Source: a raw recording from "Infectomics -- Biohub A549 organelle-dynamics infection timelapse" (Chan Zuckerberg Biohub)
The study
Live A549 human lung adenocarcinoma cells carrying fluorescent reporters are filmed on Mantis, a combined label-free and light-sheet fluorescence microscope, in three conditions: uninfected (no virus or vehicle added), dengue virus at MOI 5 and Zika virus at MOI 5. Each condition has one well here, with 81 fields.

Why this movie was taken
It is one field of the dengue well (B3), part of a systematic collection; nobody chose it for what it shows, and it may be uneventful. Left panel: fluorescence, green = CAAX-mScarlet (plasma membrane), magenta = H2B-IFP (nucleus). Right panel: label-free phase of the same field, one plane. There are 11 frames, 120 min apart, from 5 h to 25 h after infection (taking the archive's 'hours post perturbation' as the first frame); 0.260 µm per pixel. No channel reports which cells are infected. Fluorescence is a projection that may not span the cells' whole depth, shown with gamma 0.7 and fixed contrast; the brightest parts can saturate. Bleaching, drift and focus were not corrected. Fields of one well can overlap, so they are not independent replicates.

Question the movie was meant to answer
What, if anything, changes in the cells' number, shape, membrane and nuclei over this period after dengue virus is added, and does it differ from uninfected cells?

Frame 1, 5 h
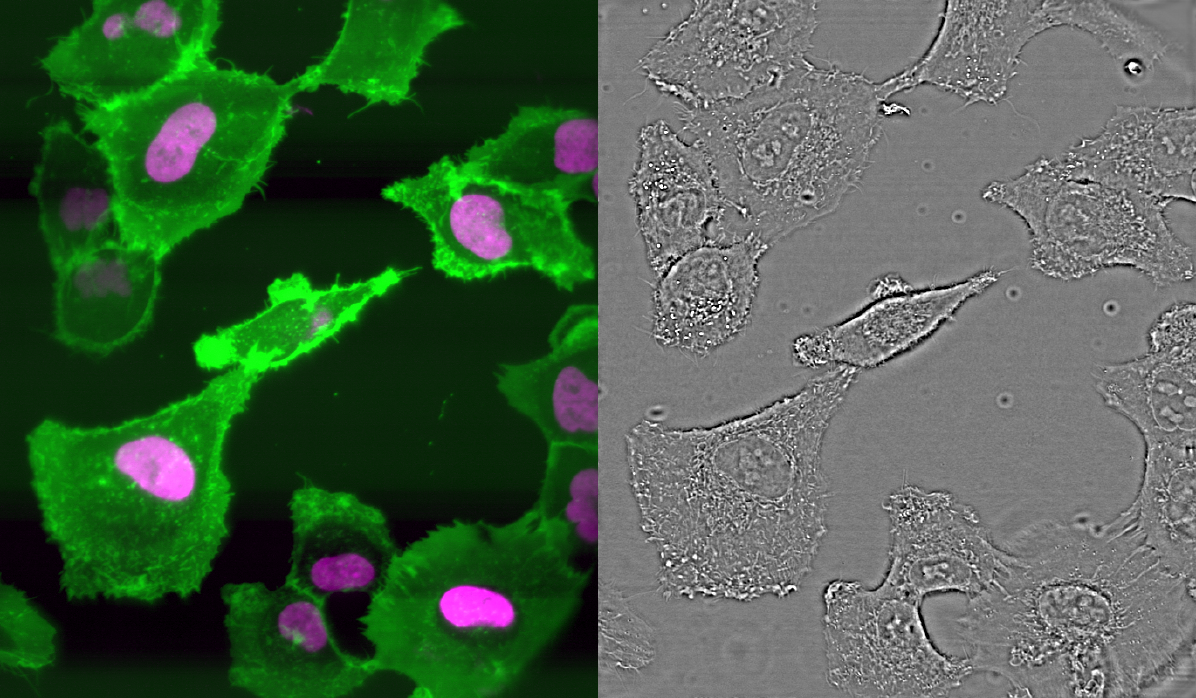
These are A549 cells, an epithelial-like lung carcinoma line that grips the substrate, crawls, and divides roughly once a day in good culture. CAAX-mScarlet is held by its lipid tail mainly in the inner leaflet of the plasma membrane, so it traces edges, ruffles and filopodia; H2B-IFP sits in chromatin and would reveal mitosis or nuclear collapse.

In other work, dengue enters by endocytosis, translates its RNA genome at the ER, and builds replication compartments from ER membrane, with progeny usually appearing from about half a day onward. At 5 h any infected cell is probably still early in that cycle. The experiment asks whether growth, shape or survival later changes, but no reporter identifies infected cells.

For now most cells look healthy: sparse, flat and well spread, fringed with fine protrusions and touching a few neighbours, with smooth interphase nuclei and nucleoli visible in phase. H2B level varies between cells, probably through uneven reporter expression. One upper cell holds two unequal nuclear bodies, perhaps from an earlier faulty division. The central spindle-shaped cell is narrow, with intense CAAX in its bulging ends and little H2B signal; its membrane is probably folded or stacked by retraction. Migration or stress could both explain it, and neither implicates virus.

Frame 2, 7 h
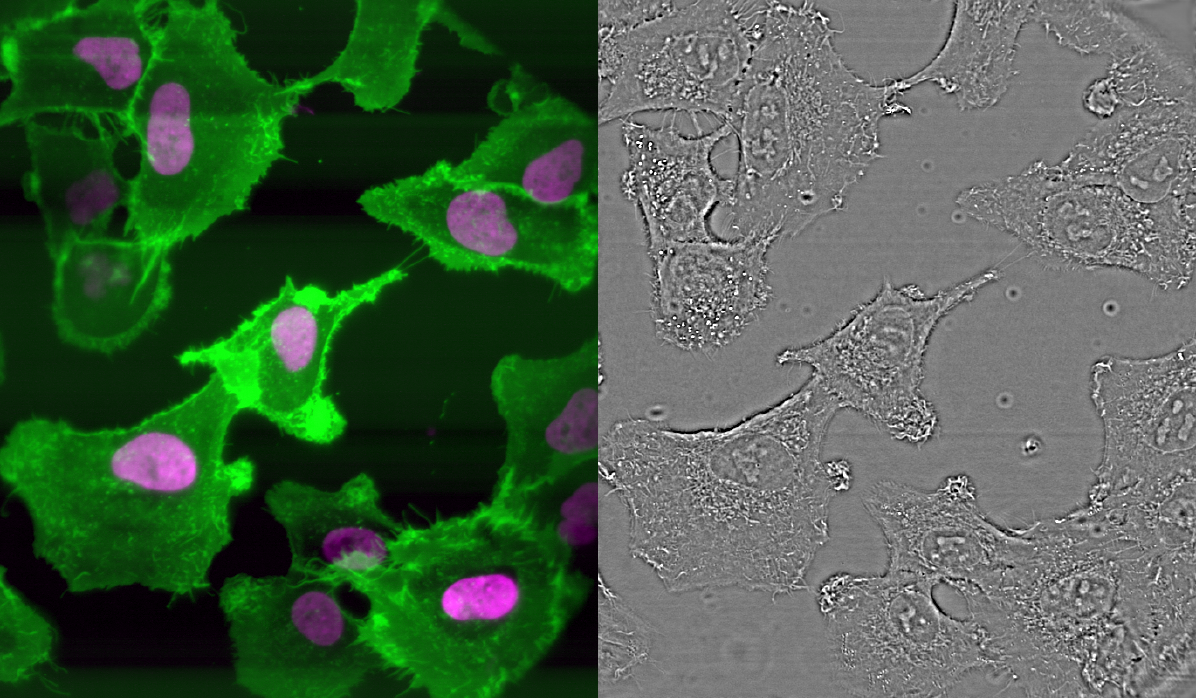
The cells are busy crawling and reshaping, with no division or death seen among those that can be followed. The central spindle cell has respread: it is broader and flatter, keeps its long arm, whose fine fibres reach toward the neighbour, and pushes out thick, CAAX-rich ruffles at other corners. Probably actin-driven protrusion and new adhesions are reversing its earlier retraction, which argues against early dying. Its nucleus now shows strong H2B, so the weak signal at 5 h probably came from a nucleus lying outside the imaged depth, not from low expression.

Similar ruffles appear on other cells, the right-hand cell spreads a smooth lamella into open space, and the large lower cell extends filopodia across its smaller neighbour's nucleus. Gaps bridged by thin strands open beside the upper cells as they pull apart. The upper cell's two nuclear bodies now look like one indented nucleus, so, if it is the same cell, they were probably lobes. Ordinary migration explains all this; a dengue effect cannot be inferred.

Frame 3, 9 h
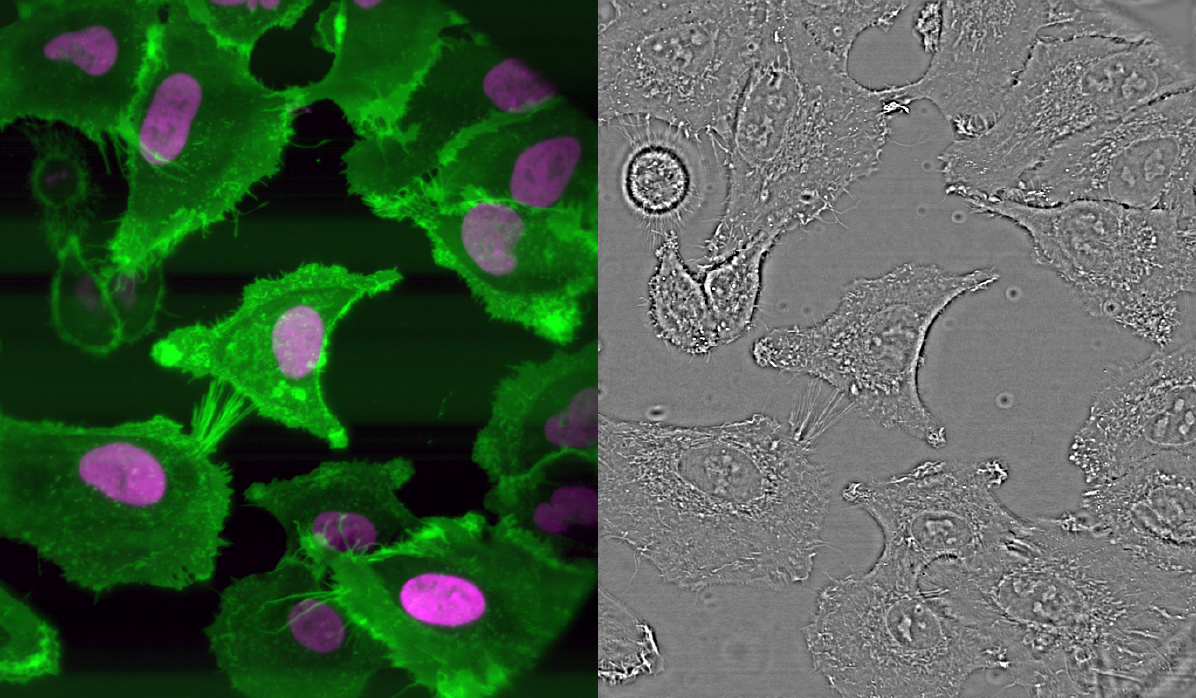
Cells at the left edge of the field have probably entered the division cycle. The dim, flat cell of 7 h has rounded into a sphere ringed by radial retraction fibres, and its faint H2B has shrunk to a small central bar. That suits mitotic rounding, with condensed chromosomes perhaps on a metaphase plate; its smooth outline argues against blebbing death, though weak signal leaves this unproven. Just below, one cell has become two small apposed cells, each with a faint nucleus and a CAAX-rich boundary between them. They are probably new daughters, with mitosis falling between frames.

The central cell spreads further and its thick ruffles thin out, so membrane once folded there is probably now flattened. It has pulled away from its lower-left neighbour, leaving a sheaf of parallel membrane fibres still attached. Upper-right cells advance into open space.

Some cells therefore still seem able to divide and migrate, but whether these carry dengue is unknown.

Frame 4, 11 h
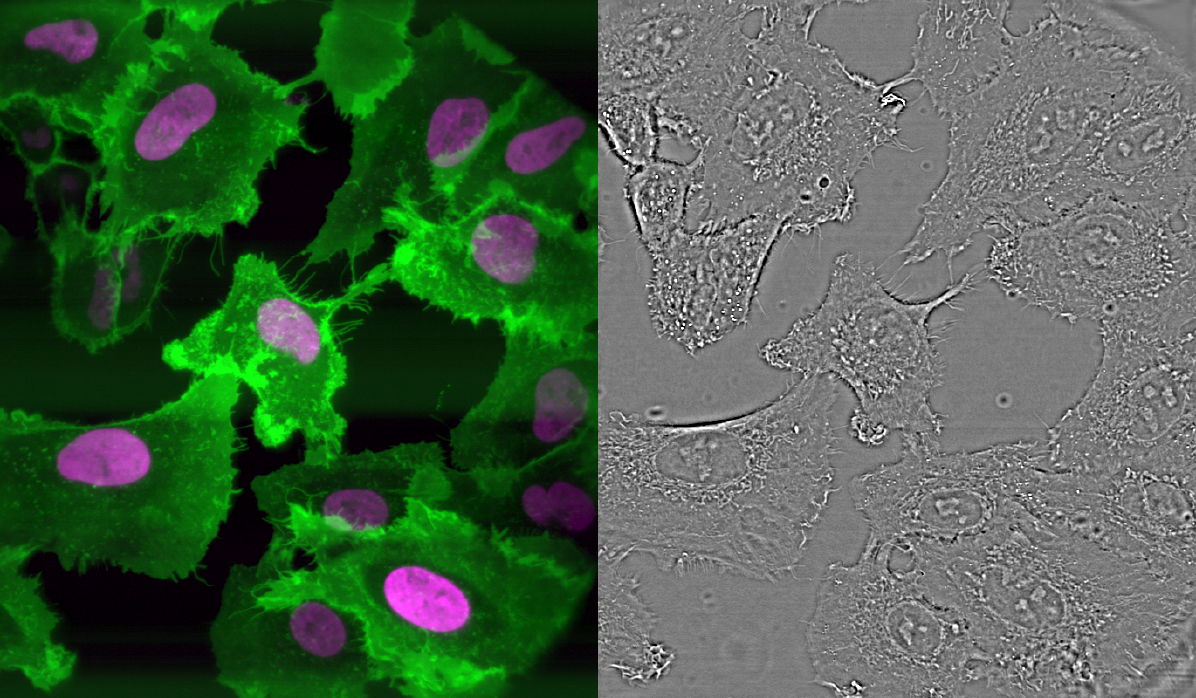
The rounded cell at the left edge has probably finished dividing. Its sphere and retraction fibres are gone, and two small apposed cells now sit in about that place, each with a faint H2B nucleus and a CAAX-outlined border. Cytokinesis itself fell between frames, but this outcome supports the mitotic reading at 9 h. The pair below is flattening back onto the substrate; its two nuclei have lengthened side by side, and a continuous CAAX-rich line still runs between them, as expected of two daughters that have respread but not moved apart.

The central cell is now tethered on several sides. Its lower-left neighbour has pushed a broad, smooth-edged protrusion to the spot where the fibres were anchored, while the central cell's long arm joins the upper-right cell. Fine fibres along the right flank suggest its edge is retracting there, and CAAX-rich folds have returned over its surface and nucleus, probably membrane released by that shrinkage.

Nuclei remain smooth and no cell is clearly dying, so dengue damage is not evident at 11 h.

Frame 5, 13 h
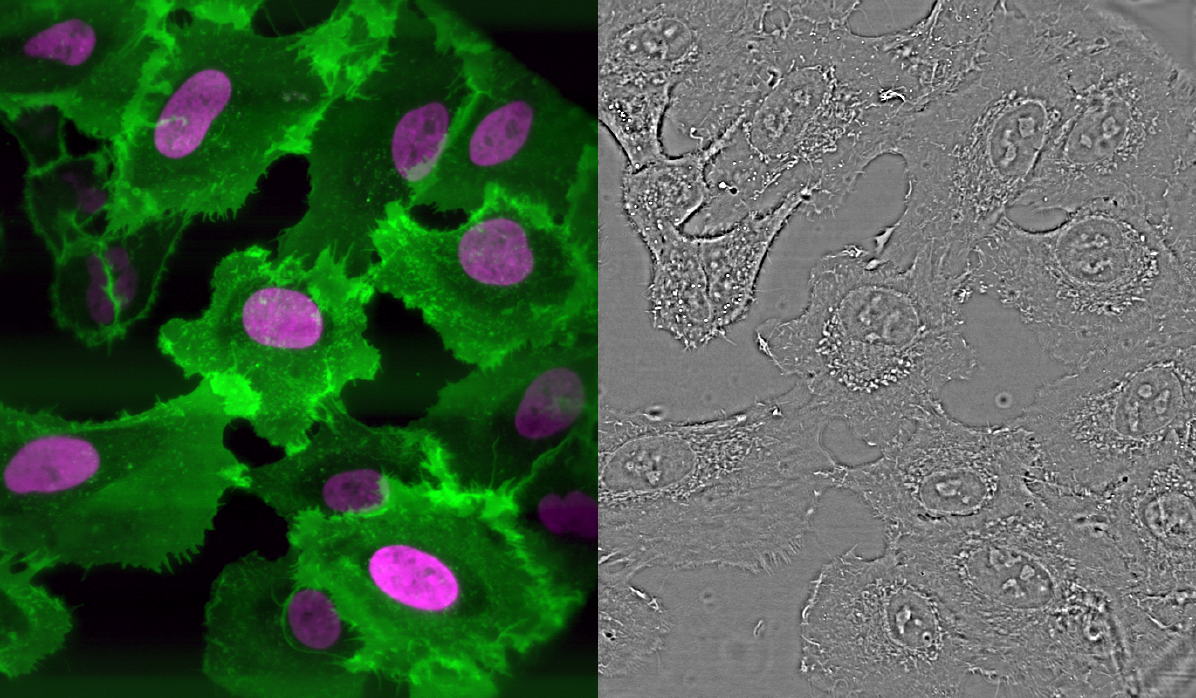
The central cell has reversed its retraction and spread in nearly every direction. The long arm and the fine fibres on its right flank are gone, replaced by broad, ruffled lamellae, and the CAAX-rich folds over its body have thinned, so stored membrane is probably being flattened out again. Its nucleus has widened by nearly a third in projected area since 11 h, as expected when a spreading cell presses it flatter. Spreading to 9 h, partial retraction at 11 h and respreading now fit motility better than progressive injury.

Its neighbours are closing the gaps too. The lower-left cell's tip meets it in a sharp, CAAX-rich patch, probably two overlapping membrane sheets, and lamellae now touch below and to the right. In the lower left-edge pair, a CAAX-rich line still separates the two nuclei, supporting two separate daughters.

Phase granules ring several nuclei more clearly. In other cells dengue protease activity starts about 8 h after infection and the ER expands with it (PMC9640912), but uninfected cells filmed alongside carry similar rings, so flatter cells or a focus shift explain them as well. No new mitosis or death is visible.

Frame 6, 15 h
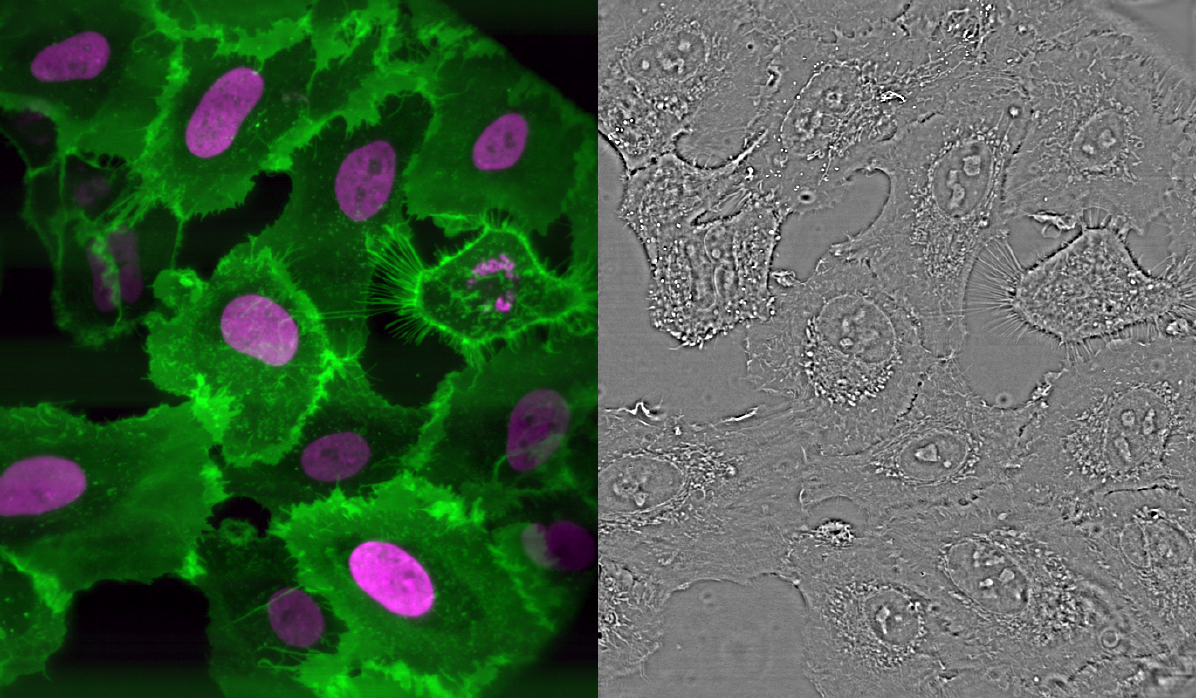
The right-hand cell has probably entered mitosis. At 13 h it was flat and ruffled with a smooth round nucleus; now its H2B is broken into condensed clumps around a clear centre, and phase shows neither nuclear outline nor nucleoli. This suits prometaphase, with the nuclear envelope dismantled and chromosomes arranged around a forming spindle, though two separate groups could also mean early anaphase or poor alignment. The cell body is drawing in as adhesions are released and the cortex tightens, leaving a fan of retraction fibres that mark its former footprint and will probably guide respreading. Apoptotic fragmentation is the alternative, but the even, unblebbed CAAX border argues against it.

The central cell stays as widely spread as at 13 h, but its outline is smoother and its ruffles are fading, with a CAAX-rich margin lying against or over its lower neighbour. The lower-left cell has spread further, narrowing the gap beside it.

The other clearly visible nuclei remain smooth. Division therefore still begins at 15 h, but whether this cell carries dengue is unknown.

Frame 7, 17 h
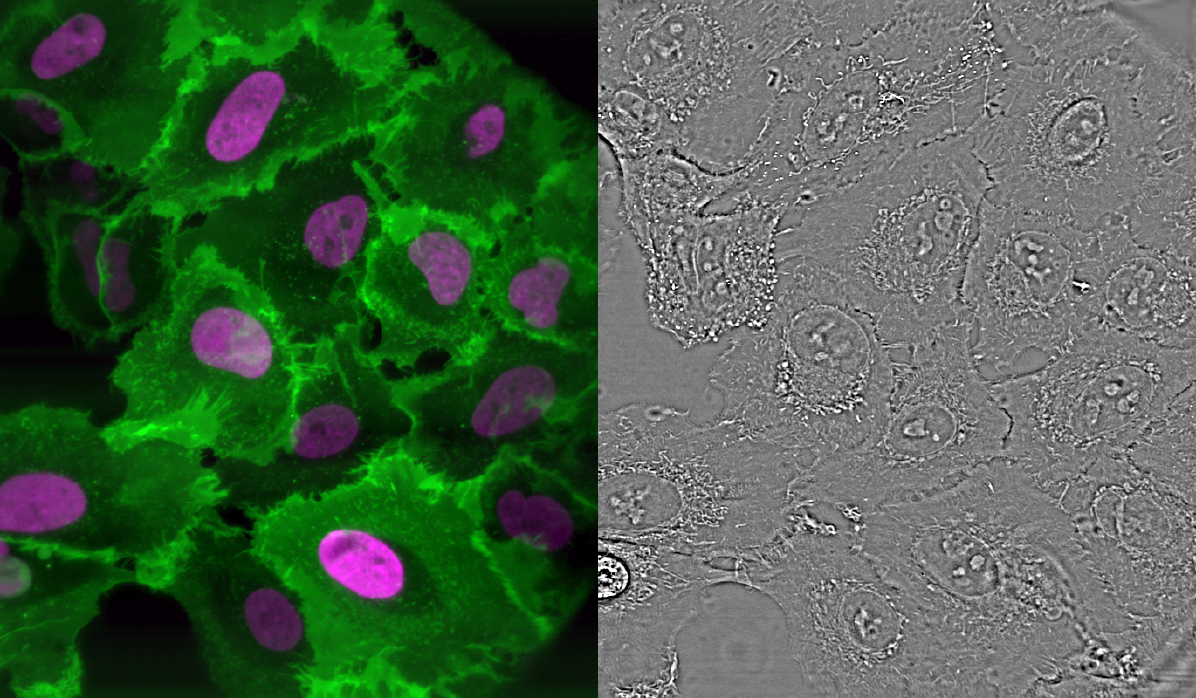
The right-hand cell has completed division. In place of the clumped chromosomes and retraction fibres there are now two flat cells, side by side, each with one nucleus of similar H2B intensity. Anaphase and cytokinesis fell between frames, but this outcome supports mitosis over apoptosis at 15 h. Both nuclei are indented yet already contain nucleoli in phase, so their envelopes have re-formed and rRNA transcription has probably resumed. The daughters have respread across most of the gap their parent opened. The cycle can therefore still be completed in this well, though nothing shows whether this cell was infected.

The lower-left cell now pushes a CAAX-rich, filopodia-fringed sheet against or over the central cell, whose own right margin reaches its neighbour's nucleus; crowding probably promotes such overlap.

The upper-right nucleus has a smaller H2B patch, but its phase outline stays fuller, so imaging depth may explain this. At the lower-left edge, a small, sharply ringed round body has appeared. It carries both H2B and CAAX signal, so it is probably a rounded or dying cell, or a corpse taken up by a neighbour, and not an empty vacuole.

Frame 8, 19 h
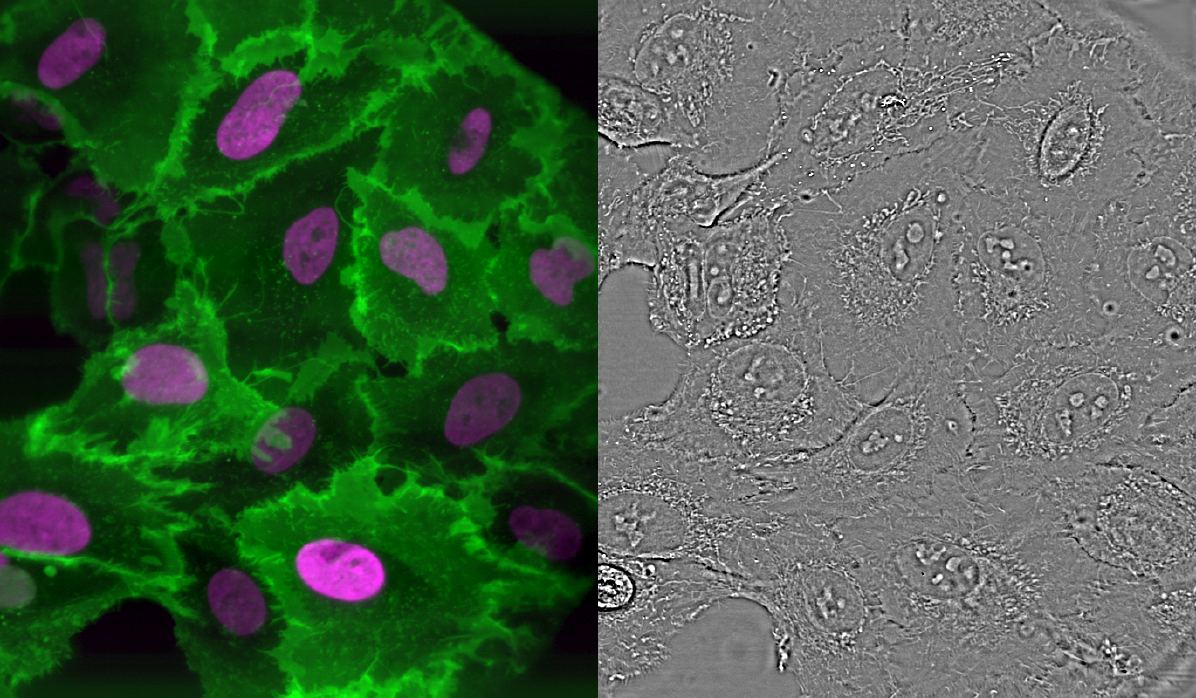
The central cell has crawled toward the open space on its left, its nucleus travelling along by nearly its own width, about 20 µm in 2 h. New lamellae lead toward the gap, while the opposite side narrows into a tapered rear trailing thin fibres and detached-looking membrane sheets. This suits directed migration: actin pushes the front as myosin contraction and adhesion release draw in the rear. CAAX-rich, finger-like patches over the lower neighbour's nucleus are probably membrane folds or contacts where the two cells overlap, not changes in its chromatin. The lower-left cell's edge has become long comb-like fingers, through protrusion or through retraction from attached points.

The upper-right nucleus is now narrow in phase as well as H2B, so imaging depth alone no longer explains it; compression or rotation may contribute. The right-hand daughters stay flat with nucleoli.

The granular ringed body at lower left persists with H2B inside it, making mitotic rounding less likely; a dying cell or an engulfed corpse is the better guess. No new mitosis or clear death of a spread cell is visible, so dengue injury is still not evident.

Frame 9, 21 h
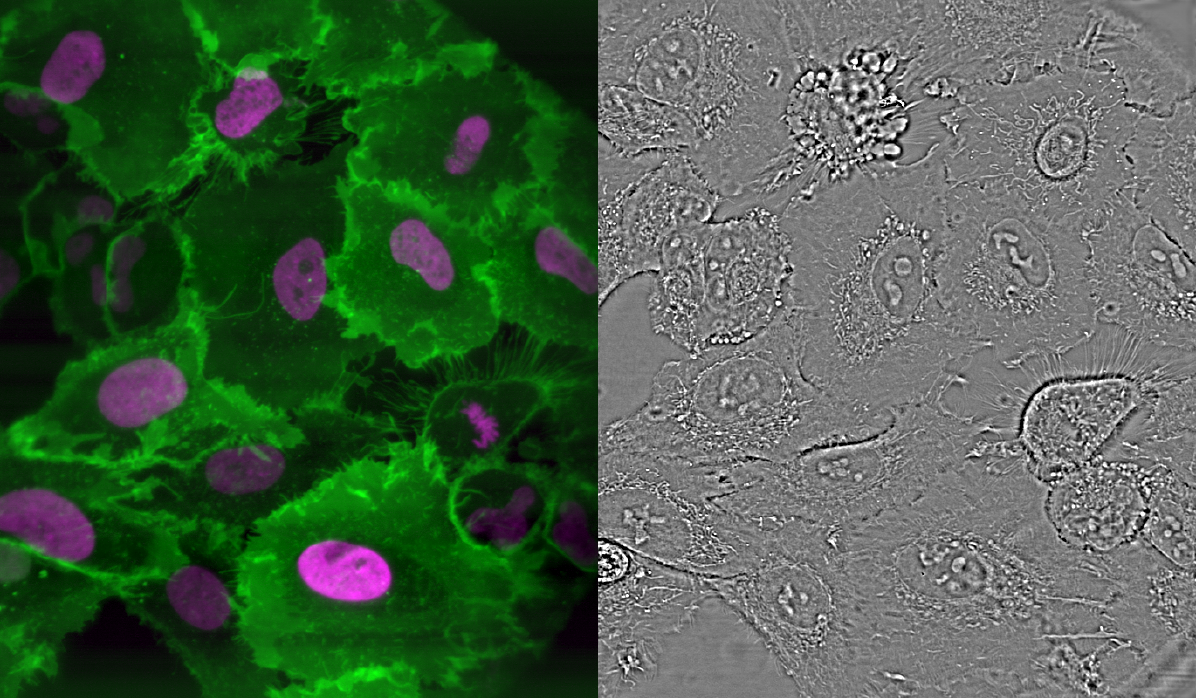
One cell is in mitosis, another pair may have just divided, and a third cell may be dying. The cell to the right of the central cell's lower neighbour has rounded and released its adhesions, leaving a fringe of retraction fibres; its smooth interphase H2B is now a narrow, jagged plate, as in metaphase with chromosomes aligned on the spindle. Just below, a rounded cell and a neighbour lie where one spread cell was, each with a faint, lobed nucleus that already shows nucleoli. They could be new daughters, but no chromosomes were caught condensed; the spread cell may instead have rounded up while another moved in from the field edge.

The upper elongated cell behaves differently. It has collapsed into a compact body covered in phase blebs, with torn-looking gaps and fibres around it. Its H2B is smaller by nearly a third and angular but neither plate-like nor fragmented, so contraction-driven blebbing in early apoptosis is more likely than mitosis; a reversible retraction remains possible. Dengue can kill cells in other work, including HepG2 liver cells (PMC3847886), but without an infection marker this single event cannot be attributed to it.

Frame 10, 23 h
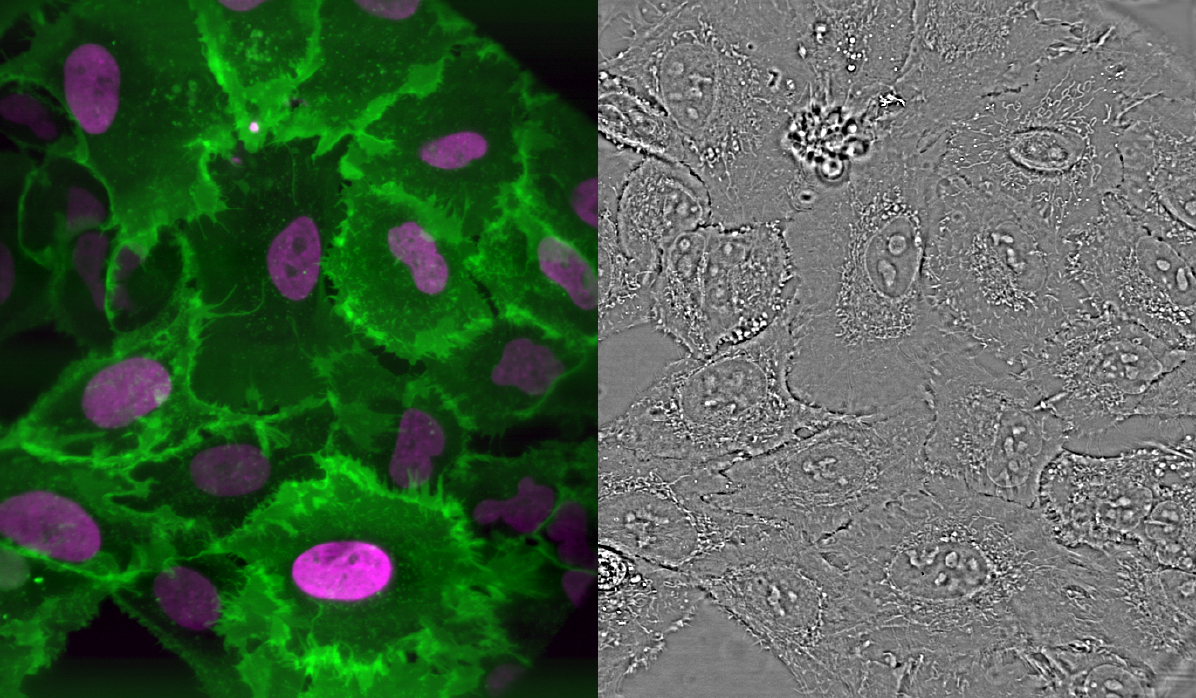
The upper blebbing cell has now died, almost certainly by apoptosis. Its smooth nucleus is gone, replaced by one tiny, intense H2B body with a fainter fragment nearby, as chromatin condensation and nuclear breakdown would produce. Phase shows a smaller clump of refractile blebs, and the spread CAAX footprint has vanished, so the reversible retraction allowed at 21 h is now unlikely. Neighbours have closed the space with CAAX-rich lamellae beneath or around the corpse, probably displacing it upward; the sheet stays nearly continuous.

Meanwhile, the metaphase cell has divided. Two flat cells occupy its former territory, each with an indented nucleus and nucleoli already re-formed. The small pair below is also respreading, more slowly.

The upper-right nucleus has turned by about 50° while its H2B stays narrow, which supports rotation.

Death and successful division thus occur side by side in this dengue-exposed field. Three uninfected fields filmed over the same hours show no comparable blebbed collapse, which makes a dengue contribution more plausible, but one death in one field could still be spontaneous or light-induced.

